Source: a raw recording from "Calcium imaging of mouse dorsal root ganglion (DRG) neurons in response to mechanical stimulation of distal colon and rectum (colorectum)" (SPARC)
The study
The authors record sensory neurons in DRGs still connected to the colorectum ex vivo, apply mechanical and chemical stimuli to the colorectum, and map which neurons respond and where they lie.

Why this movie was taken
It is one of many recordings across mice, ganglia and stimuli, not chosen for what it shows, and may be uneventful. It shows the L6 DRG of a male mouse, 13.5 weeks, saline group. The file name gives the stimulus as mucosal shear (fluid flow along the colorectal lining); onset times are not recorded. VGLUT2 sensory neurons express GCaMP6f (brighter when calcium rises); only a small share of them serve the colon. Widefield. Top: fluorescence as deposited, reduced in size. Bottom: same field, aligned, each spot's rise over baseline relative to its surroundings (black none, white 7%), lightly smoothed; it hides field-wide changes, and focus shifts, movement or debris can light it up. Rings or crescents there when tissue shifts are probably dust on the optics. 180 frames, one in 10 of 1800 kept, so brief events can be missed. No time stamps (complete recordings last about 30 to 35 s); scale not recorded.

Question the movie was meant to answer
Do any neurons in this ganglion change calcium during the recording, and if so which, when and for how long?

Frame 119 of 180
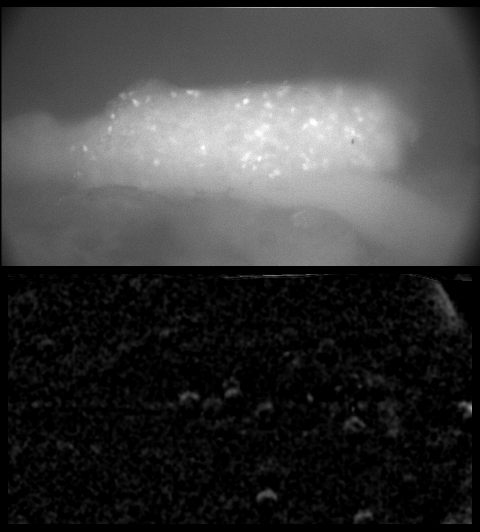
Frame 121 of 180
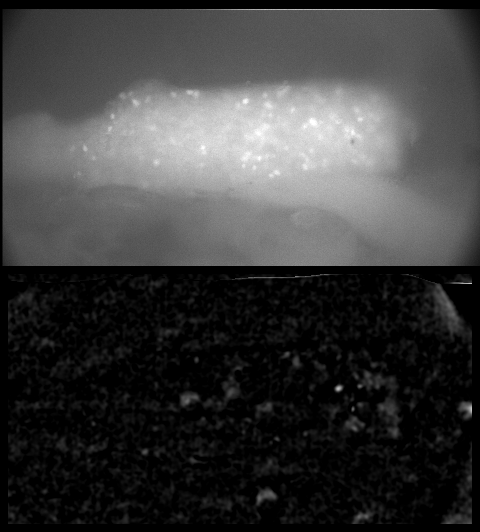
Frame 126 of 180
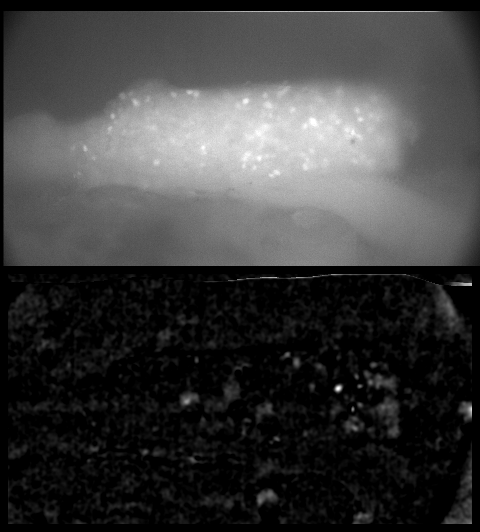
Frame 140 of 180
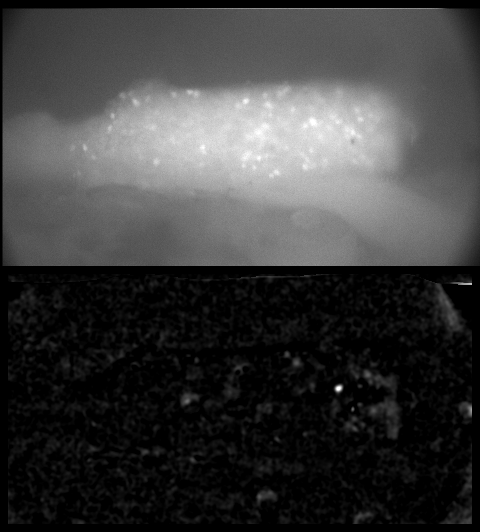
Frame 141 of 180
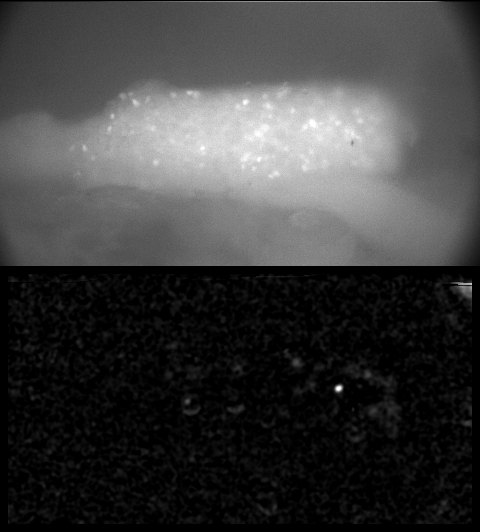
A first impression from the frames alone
Seconds-long calcium plateau that survives a tissue snap-back, then ends abruptly. Frames: the spot stays at or above the top of the map scale from about 126 to 142. At 141 to 142 the blunt-end patch and the spot beside the fleck collapse but this spot does not, then it dims by 144 and is nearly gone at 149. Knowledge: somatic GCaMP6f after a spike is reported to return to baseline within 1 to 2 s (PMC6513768). Inference: the cell probably fired for about 4 s (assuming a 30 to 35 s recording) and stopped soon after the tissue returned, as a slowly adapting afferent would. The display saturates, so adaptation within the plateau cannot be judged from it.

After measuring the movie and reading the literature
Gut sensory neuron stays active, then stops
One nerve cell, probably a stretch sensor wired to the gut, stayed lit for about four seconds while the tissue was pushed aside, then began to fade within a fraction of a second of the tissue springing back.

What could not be tested comes first: there is no nerve recording and no stimulus clock, so spiking and the stimulus are inferred. Everything below concerns one neuron.

It switches on around frame 120, holds a steady level until about 141 and fades by about 150. The display first used was saturated; the raw panel is not clipped at this cell. With local alignment the rise is about 9% and flat over frames 128-140, whether or not the cell is hidden from the registration. The tissue springs back between frames 140 and 141, yet the cell is still at 9.7% at 141 and 8.4% at 142. None of 87 control locations matches it.

Could processing have made it? Alignment changes the height, 7% or 9%, and 1-2% changes appear elsewhere during the shift, but the signal outlasts the shift. Keeping one frame in ten cannot create a four-second plateau, though it hides single spikes and blurs the stop time. Synthetic cells added at six places came back as injected: bursts were gone by frame 140 in six of six, and plateaus survived in six of six.

Activity was not strictly constant. The estimated drive is highest in the first two frames and falls by 25-58% later, depending on the decay constant assumed. That suits a slowly adapting afferent with an onset burst, not a non-adapting one.

The same cell responds in the distension recording from this plane. Over its three displaced episodes, here and there, the drive falls within a few kept frames of the tissue's return, though it lingers in one. Of its other three episodes, one stops sharply with hardly any movement and one, frames 10-37 here, ends gradually. So movement is not required. Flatness of the long distension plateau depends on how the frames are aligned. Another neuron there stays bright long after release, so the stop belongs to this cell and not to the ganglion.

A mechanically driven colorectal afferent is the best reading, and it is ordinary. The source paper uses 5-s pressure steps and describes afferents answering both distension and shear. The nearest paper, PMC6513768, reports 1-2 s recovery and summation above 0.5 Hz, which predicts such plateaus. What remains new is one cell's stop time. I could not see their figures.

One loose end: the paper says shear usually evokes spikes below 2 Hz, yet this 'shear' run gives a distension-like plateau and lacks the rhythmic displacement of the layer-2 shear run. Flow may have stretched the gut, or the label may be incomplete; only valve timing can tell.

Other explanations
Motion or focus artefact (about 4%): 1-2% changes do occur elsewhere during the shift, but 0 of 87 sites match, the signal outlasts the shift, and the same cell rises in lyr1_1 frames 50-78 with a border of 0-1 rows.

One initial burst with slow clearance (about 2%): 0 of 6 injected bursts survive to frame 140, for a decay of 3.9 frames.

Calcium entry or store release sustained without spikes (about 7%): not excluded; needs a nerve recording.

Pull on the ganglion or root exciting the neuron directly (about 7%): would still be real activity; the lyr1_1 frames 50-78 episode without large displacement argues against it, but cannot exclude it for the displaced episodes.

Stimulus not pure shear: open, and compatible with the main account.

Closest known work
Nearest opened: PMC6513768. Same preparation; somatic GCaMP6f returns to baseline in 1-2 s, transients sum above 0.5 Hz, and above 4 Hz intensity is a proxy for rate; Figure 3B-C plots distension and shear responses by caption. Left as new: only the stop time of one cell relative to tissue release.

PMC7991386 (opened): same dataset family, response classes and motion correction; this cell is not described in the passages read.

PMC3791392 (not opened, found): stretch-activated firing of mouse colon afferent endings, imaged at the endings rather than the somata. PMC12401814 and PMC6288476 (not opened): colorectal afferent background.

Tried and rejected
Reading the plateau from the map (saturated, smoothed in time). Treating the frame-141 step as an off-burst (mostly a registration effect). My earlier figure of about 15% adaptation left out frames 120-121 and is replaced. Flatness of the lyr1_1 plateau: about 10.3% and flat with free local registration, but it rises at 0.12 +- 0.02% per frame when shifts are capped at 2 px, and ramps from about 4 to 10% with whole-ganglion registration, so flatness there is not secure. Its decays vary, tau 2.8 to 5.7 frames. Layer 2: a weak signal near the position, identity not secure; it does not rise during a 9-23 row displacement in lyr2_1, which argues against motion but, if it is the same cell, against a response to every displacement. Other cells in lyr1_1: one fades after release (5.2% at 157-160, 0.3% at 165-170); one persists (3.8% before, 3.3% at 165-170, 2.6% at the end), so stopping at release is not general. My 'blunt end' pixel missed the patch, so its collapse is judged by eye. Searches found no report of afferent silence at displacement release, which is not proof of absence.

